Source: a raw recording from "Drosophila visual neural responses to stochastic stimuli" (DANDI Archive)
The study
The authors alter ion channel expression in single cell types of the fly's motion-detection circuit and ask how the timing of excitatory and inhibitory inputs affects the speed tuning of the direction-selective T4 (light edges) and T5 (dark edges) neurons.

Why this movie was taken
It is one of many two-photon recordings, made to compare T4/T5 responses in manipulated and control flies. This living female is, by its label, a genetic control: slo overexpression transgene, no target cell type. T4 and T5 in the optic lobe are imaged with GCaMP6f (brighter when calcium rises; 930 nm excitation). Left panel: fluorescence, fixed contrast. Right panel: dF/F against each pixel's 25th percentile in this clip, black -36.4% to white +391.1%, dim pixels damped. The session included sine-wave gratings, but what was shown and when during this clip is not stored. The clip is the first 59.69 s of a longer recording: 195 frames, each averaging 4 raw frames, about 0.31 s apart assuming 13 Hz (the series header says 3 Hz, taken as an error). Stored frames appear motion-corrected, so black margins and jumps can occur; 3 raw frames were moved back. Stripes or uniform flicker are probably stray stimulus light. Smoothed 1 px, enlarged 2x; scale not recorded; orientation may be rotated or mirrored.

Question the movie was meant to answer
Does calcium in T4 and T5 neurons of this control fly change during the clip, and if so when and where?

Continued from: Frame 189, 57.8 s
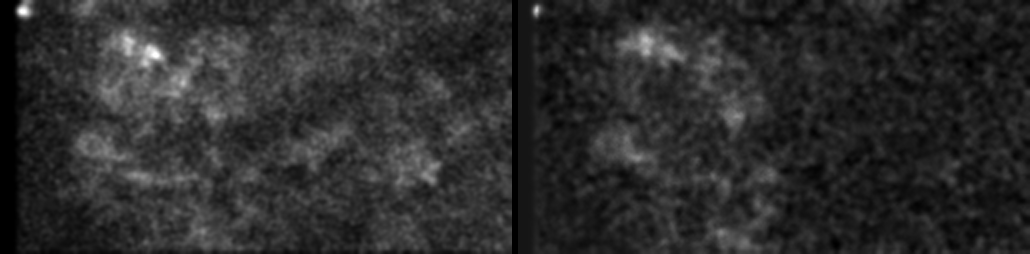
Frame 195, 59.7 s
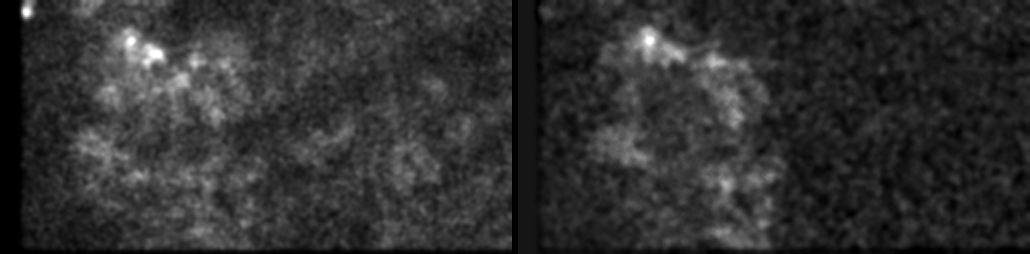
The third sustained T4/T5 response is still recruiting processes when the clip ends, nearly 3 s after it began. The stronger clump passes the dF/F display limit at its core by 58.5 s and then holds roughly level, while its neighbour and the patch farther along the active side still climb slowly. The band toward the quiet side keeps building, from about 70% at 57.8 s to over 90%, and becomes a nearly continuous chain by 59.4 to 59.7 s. The band thus starts early but completes late, so it probably contains processes reached at different times, and recruitment order remains variable. Motion arriving over several receptive fields, or weaker drive building up, could explain this.

Most of the opposite side stays near baseline apart from the brief border spot at onset, probably because those processes prefer another direction or are weakly driven. The three sustained responses began near 8.0, 32.0 and 56.9 s, 24 to 25 s apart, which suggests repeated stimuli rather than spontaneous activity. The brief waves at 24 and 47 s fall between them, about 23 s apart, and may be a second event of the same stimulus cycle.

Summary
From other work, T4 and T5 dendrites combine excitatory and inhibitory inputs with different delays, so motion in the preferred direction depolarises the cell and admits calcium; their axons sort by direction into four lobula plate layers. Here these neurons rest until a small rise at 8.0 s. By 8.6 s two adjoining clumps on one side reach the dF/F display limit. Calcium peaks at 12.3 s, falls until about 16 s, holds on a plateau until 22 s and is near rest by 26.2 s. Much the same processes respond more weakly from 32.0 s; the steep fall ends near 39 s, but a residue of about 30% lasts until 47 s. A third sustained response begins at 56.9 s and is still active at 59.7 s. Two brief waves cross the active side: toward the quiet side at 23.7 to 24.9 s, and back the other way at 46.5 to 47.7 s. The opposite side stays near baseline except for a small border spot at the onsets of 8.3 and 56.9 s. Tissue movement blurs some frames, notably 35.4 and 35.7 s.

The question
Yes: calcium in this control fly's T4/T5 neurons rises and falls repeatedly, and the movie shows when and where. The 0.0 s frame shows rest, 12.3 s the strongest response, 26.2 s near recovery, 36.9 s the waning second response, and 59.7 s the sustained third. The 8.3, 32.3 and 56.9 s frames show the onsets, and 24.6 and 46.8 s the waves. Nearly all activity is on one side of the imaged neuropil; the sustained responses recur in the same patches, while the waves spare the main clumps. Landmarks hold still through these events, so movement is an unlikely cause. Stray light probably adds a small, even lift. Five other flies of the study respond at similar times, so these events are probably driven by the stimulus. The movie cannot show which cells are T4 or T5, which layer they occupy, or what was shown, so direction and speed tuning remain unknown.

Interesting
1. Activity travels across the neuropil, and its direction reverses. It moves toward the quiet side at 12.3 to 12.9 s and 23.7 to 24.9 s, and away from it at 34.5 to 35.1 s and 46.5 to 47.7 s. Most of the other flies show the same directions at the same times. An edge or bar sweeping over a retinotopic map, in opposite directions in the two cycles, would do this. Confidence is high for the order of the two brief waves and moderate for the cause. Mapping receptive fields with stimulus times recorded would test it.

2. Calcium stays raised long after each peak, then drains within a few seconds of the brief wave or just before it. The even background lift follows the same course, here and in the other flies. Perhaps a bright edge starts each cycle and a dark edge ends it, so that T4 serves the first event and T5 the second. Confidence is low, because this rests on stray light. Separate bright and dark edges, or silencing T4 or T5, would test it.

3. Recruitment order is not fixed. The band toward the quiet side lags the clumps in the second response but starts before them in the third. Different motion directions could reach these receptive fields in different orders. Confidence is moderate, with so few events. Repeating each direction many times and imaging faster would separate this from noise.

